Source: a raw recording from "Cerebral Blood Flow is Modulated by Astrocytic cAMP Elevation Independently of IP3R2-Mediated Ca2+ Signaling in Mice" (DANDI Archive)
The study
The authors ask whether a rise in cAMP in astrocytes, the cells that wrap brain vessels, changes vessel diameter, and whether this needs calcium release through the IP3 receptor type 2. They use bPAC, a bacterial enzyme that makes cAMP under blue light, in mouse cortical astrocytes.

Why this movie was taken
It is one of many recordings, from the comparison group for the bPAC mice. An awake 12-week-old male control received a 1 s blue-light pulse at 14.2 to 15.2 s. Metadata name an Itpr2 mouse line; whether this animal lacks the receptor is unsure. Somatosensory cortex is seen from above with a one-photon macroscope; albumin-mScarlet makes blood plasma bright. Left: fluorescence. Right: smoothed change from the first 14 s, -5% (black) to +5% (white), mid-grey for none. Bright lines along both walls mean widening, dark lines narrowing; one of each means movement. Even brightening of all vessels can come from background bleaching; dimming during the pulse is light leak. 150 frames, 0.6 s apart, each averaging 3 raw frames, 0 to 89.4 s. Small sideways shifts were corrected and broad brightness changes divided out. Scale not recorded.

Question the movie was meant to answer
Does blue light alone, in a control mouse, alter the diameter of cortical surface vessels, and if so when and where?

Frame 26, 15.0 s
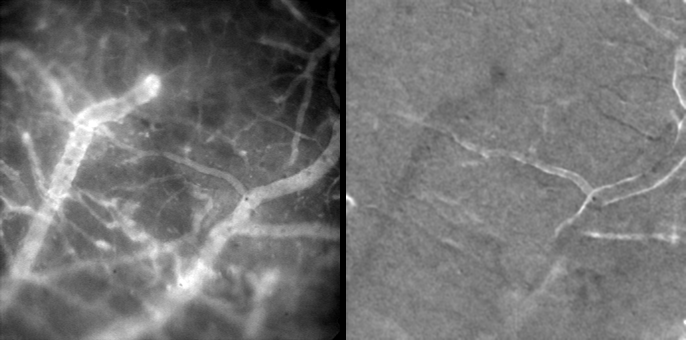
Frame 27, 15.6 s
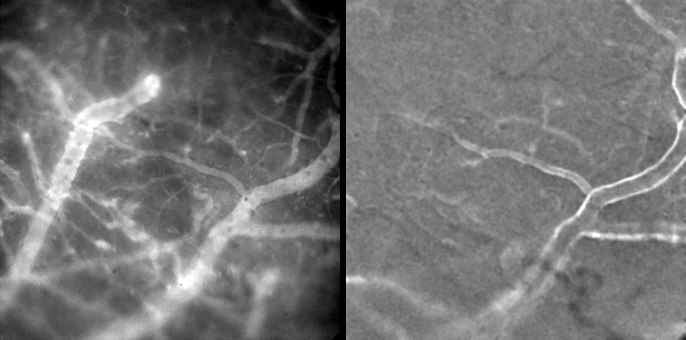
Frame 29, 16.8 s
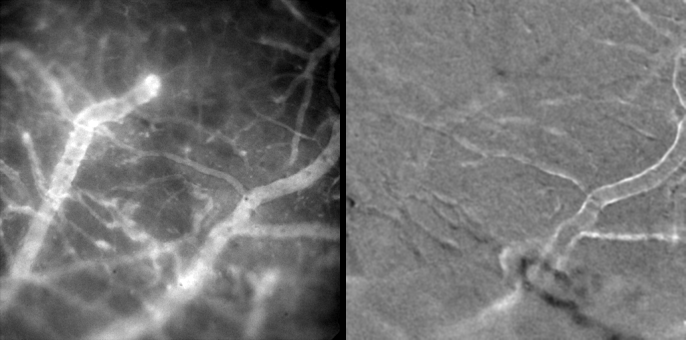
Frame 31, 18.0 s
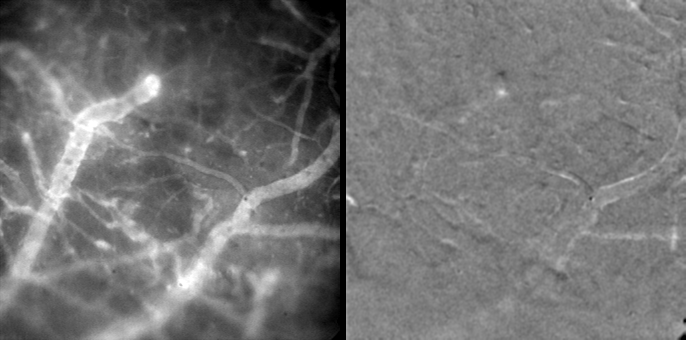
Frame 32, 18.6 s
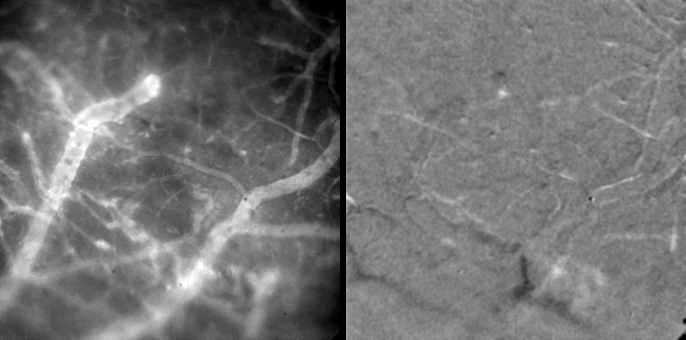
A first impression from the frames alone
Control arterial tree dilates during a 1 s blue pulse and recovers within about 5 s, while the vein-like trunk does not. Seen: plasma marker fills in along both walls of the arterial tree at 15.0 s, before the pulse ends. By the notes' measurements the tree peaks at 15.6-16.2 s (about 12-20% for the trunk), is about 3% wider at 18.0 s and is at rest by 20.4-21.0 s; the left trunk stays within 1-2%. It outlasts the light and is paired, so neither leak nor displacement explains it. Known: blue light relaxes arteriolar smooth muscle in naive mice and spares surface veins (PMC5290324). Inference: an onset under 1 s over the whole visible tree favours light acting directly on muscle, but seeing the flash, startle or arousal is not excluded. Any fast early dilation in bPAC mice would contain this component.

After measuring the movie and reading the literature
Control arteries briefly widen after a blue flash
In 3 of 4 recordings from control mice (2 of 3 animals), surface arteries of the brain widened by about 8-21% around and just after a one-second blue flash while large veins did not, which was already published for a very similar set-up and may come from the mouse noticing the light.

No sham trial, eye shield, pupil or movement record was available, so the cause of this response is untested. What is seen is firm. In this awake control mouse all five measured segments of the right arterial tree widen by about 12-16% at 15.6-16.2 s, fall to about +2% by 18 s and are near rest by 20.4 s, while two stretches of the vein-like trunk change by about 1% or less at the peak. In each arterial segment none of 129 other windows has as large a rise. Global shift is 0.05 px or less, and averaging or brightness division would not widen a vessel at both walls for 2.5 s.

The timing in the first reading is too strong. The leak shows that frame 25 lies wholly inside the pulse, yet it shows only about +1%; frame 26, about one third in the pulse, shows +6.6%. The start is 0.6-1.2 s after light onset. Neither this nor the response over the whole tree favours direct action on muscle.

The response exceeds spontaneous changes in 3 of 4 control recordings, from 2 of 3 control mice. The third control mouse widens only within its spontaneous range, and so do both bPAC mice, whose measured segments are mixed in sign in one. The claim therefore reaches no further than these two control animals. One segment in the second mouse gave opposite signs by two methods.

I favour the mouse noticing the flash (about 65%). Tissue jitter, taken away from changing vessels, ranks first or second of 149 steps around the pulse in 4 of 4 control recordings and 1 of 2 bPAC movies. It may in part be leak or a consequence of dilation. Smaller dilations of the same trees occur with no light in both responding mice. Locomotion-evoked pial dilation starts after about 0.6 s (PMC7556878). Direct relaxation of muscle by blue light is the main rival (about 25%): it is shown under ketamine-xylazine and spares veins (PMC5290324).

The result is not new. PMC10487464, with the same reporter and a near-identical set-up, reports 17.9% dilation in awake control mice under a 3 s blue LED, thinks visual sensing and startle conceivable, and does not exclude direct light; a 1 s flash under urethane had no effect on penetrating arterioles. What remains is a shorter pulse, a vein comparison and the jitter. The source paper could not be read; its record lists control and startle comparisons, so it probably plots this. The practical lesson, that early dilation in bPAC mice may contain a flash component, is already implied in print.

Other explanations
A. Direct relaxation of arterial muscle by blue light, about 25% as main cause; a minor share cannot be excluded. FOR: shown in naive ketamine-xylazine mice, sparing veins (PMC5290324). AGAINST: similar smaller dilations without light; no dilation to a 1 s flash under urethane in PMC10487464. A delay of 0.6-1.2 s and onset over the whole visible tree do not separate A from arousal. Power and spread of light here are unknown.
B. Chance vasomotion at the pulse, about 3% for the main movie. AGAINST: 0 of 129 other windows reach it in all 5 segments, and 3 of 4 control recordings show it. It remains possible for 16130382 and both bPAC movies.
C. Leak, focus or displacement, about 2%. AGAINST: outlasts the leak, paired walls, vein unchanged, shift 0.05 px or less.
D. Passive stretch by a blood-pressure surge, or heating, about 5%. Not testable here; pressure would be part of an arousal response.

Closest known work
PMC10487464 (opened), nearest: same albumin-mScarlet reporter, awake mice, thinned skull, macroscope, somatosensory cortex, blue LED; controls dilate 17.9 +/- 1.2% (14 arterioles, 5 mice), conceivably from visual sensing and startle, direct light not excluded. Differs: 3 s pulse, C57BL/6 controls, transient described as lasting 10 s; here 1 s pulse, half-height 2.5 s, Itpr2 strain in metadata. Left as new: little beyond the shorter pulse, the vein comparison and the jitter.
PMC5290324 (opened): direct photodilation of arterioles, veins spared; anaesthetised, fibre light, trains or 100 ms pulses, vein comparison in olfactory bulb.
PMC7556878 (passages read): locomotion-evoked pial dilation, awake, onset 0.59 s; no light.
PMC4686123 (opened; only its abstract returned): brain illumination activates retina and alters behaviour, most for red light; no vessels.
PMC4468581 (search abstract only): fast flow rise with astrocyte ChR2.

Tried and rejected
Whole-field shift as explanation: too small. Baseline-referenced tile motion: confounded by slow drift, replaced by frame-to-frame jitter, then repeated without dilating tiles. Fixed-threshold widths: biased down by leak in f25. Unstable or contradictory fits, not used as support: 16130367 art1; 16130385 art3 (+16.8% against -8.4%) and vein2; 16130373 vein. In 16130367 one segment reads +5.9% and another -5.3% though the difference map shows bright walls. The large vein of 16130369 drifts down to about -7% by the end (a check plot). Comparing size in bPAC and control mice: dropped, because spontaneous vasomotion is large (16130373) or vessels small (16130367).

